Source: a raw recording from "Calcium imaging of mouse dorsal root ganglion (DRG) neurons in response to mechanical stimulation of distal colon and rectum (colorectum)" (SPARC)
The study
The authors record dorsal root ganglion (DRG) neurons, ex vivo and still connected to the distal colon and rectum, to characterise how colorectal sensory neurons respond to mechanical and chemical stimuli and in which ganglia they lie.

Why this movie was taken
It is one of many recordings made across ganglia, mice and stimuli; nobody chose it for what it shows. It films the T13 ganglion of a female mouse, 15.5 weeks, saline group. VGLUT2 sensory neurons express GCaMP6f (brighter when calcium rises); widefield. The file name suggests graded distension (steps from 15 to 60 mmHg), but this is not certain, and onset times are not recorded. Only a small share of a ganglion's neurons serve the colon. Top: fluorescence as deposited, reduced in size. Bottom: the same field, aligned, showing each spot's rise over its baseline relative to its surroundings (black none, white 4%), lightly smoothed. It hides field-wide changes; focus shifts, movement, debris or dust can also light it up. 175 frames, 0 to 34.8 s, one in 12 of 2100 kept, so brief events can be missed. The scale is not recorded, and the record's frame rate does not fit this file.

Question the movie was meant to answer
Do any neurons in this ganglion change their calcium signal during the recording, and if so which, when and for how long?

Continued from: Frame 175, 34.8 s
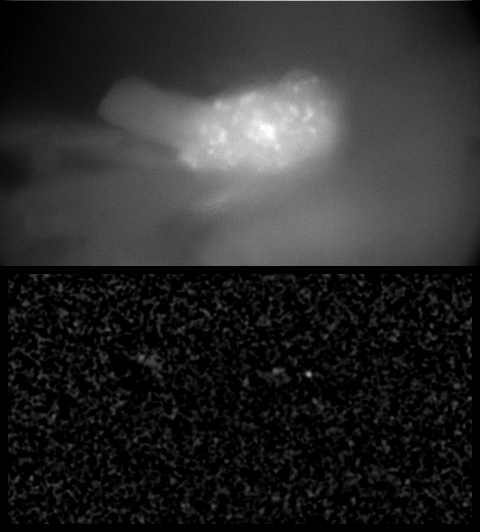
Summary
The T13 ganglion holds sensory somata that work largely as independent lines from peripheral endings to the spinal cord; splanchnic colonic afferents have their somata at about this level, T10–L1 [PMC6288476]. When spikes reach a soma, calcium enters and GCaMP6f brightens, then dims as the cell clears it. The preparation itself reveals a probable stimulus. It is pulled four times, each farther than the last, at about 4.8–9.6, 11.2–16.0, 17.6–22.6 and 24.2–29.0 s, easing between. That matches 5 s pressure steps used in this kind of preparation [PMC6513768]. The other distension recordings of this ganglion that were compared also show stepped pulls, and a flow recording at the same depth does not. Against this, most neurons fire on their own schedule: an upper-margin cell bursts at 0.2 s and 3.0–4.4 s, before any pull, and several others discharge weakly throughout. A lower neuron is silent through the first two pulls, then discharges five times in the last two. A far-end neuron rises as the last pull eases and stays up to 34.8 s.

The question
Largely answered: some neurons do change their calcium. Three are best supported: the upper-margin cell (0.2–1.4 s, 3.0–5.2 s and weakly near 31.2 s), the lower cell (peaks near 18.4, 20.2, 22.2, 24.8 and 27.4 s, each lasting a second or two, plus a tail at 0.0 s) and the far-end cell (29.2–34.8 s, continuing when filming stops). Four more recur at about 1–2%: the far upper-margin cell about a dozen times, its neighbour along the upper side (near 3.4, 9.0, 17.0, 21.6, 24.6, 30.8 and 34.8 s), an interior cell (near 0.8, 5.2, 9.6, 15.6, 29.0 and 31.2 s) and one deep in the far end (near 11.8, 17.0, 25.0 and 34.6 s). A lower-margin cell is up once, from 2.6 s to beyond 4.2 s. Only the lower cell's firing follows the strongest pulls. Pressure was not recorded, so the steps are inferred, and colonic origin is unproven. Sparse sampling leaves the number of active cells uncertain.

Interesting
1. The lower neuron fires in the two largest pulls and not the two smaller, as a high-threshold stretch afferent might. The discharges are convincing and movement does not explain them, since they come and go while the tissue is held. The link to stretch is tentative: the cell was also active before 0.0 s, and it gave no clear response in two other distension recordings, though these were at other depths. Repeated steps at this depth, with recorded pressure and retrograde labelling, would test it.

2. The far-end neuron starts as the last pull eases and stays up for over five seconds. It may fire after release or spontaneously, or clear calcium slowly. Its persistence is fairly secure, its cause is not. Electrical recording through repeated releases would separate these.

3. The far upper-margin neuron fires before, during and between pulls, and fires even more often in a recording made with flow along the gut lining. Spontaneous firing seems likeliest, perhaps from the ending or from injury to its axon during dissection. Silencing the peripheral nerve would show whether input is needed.

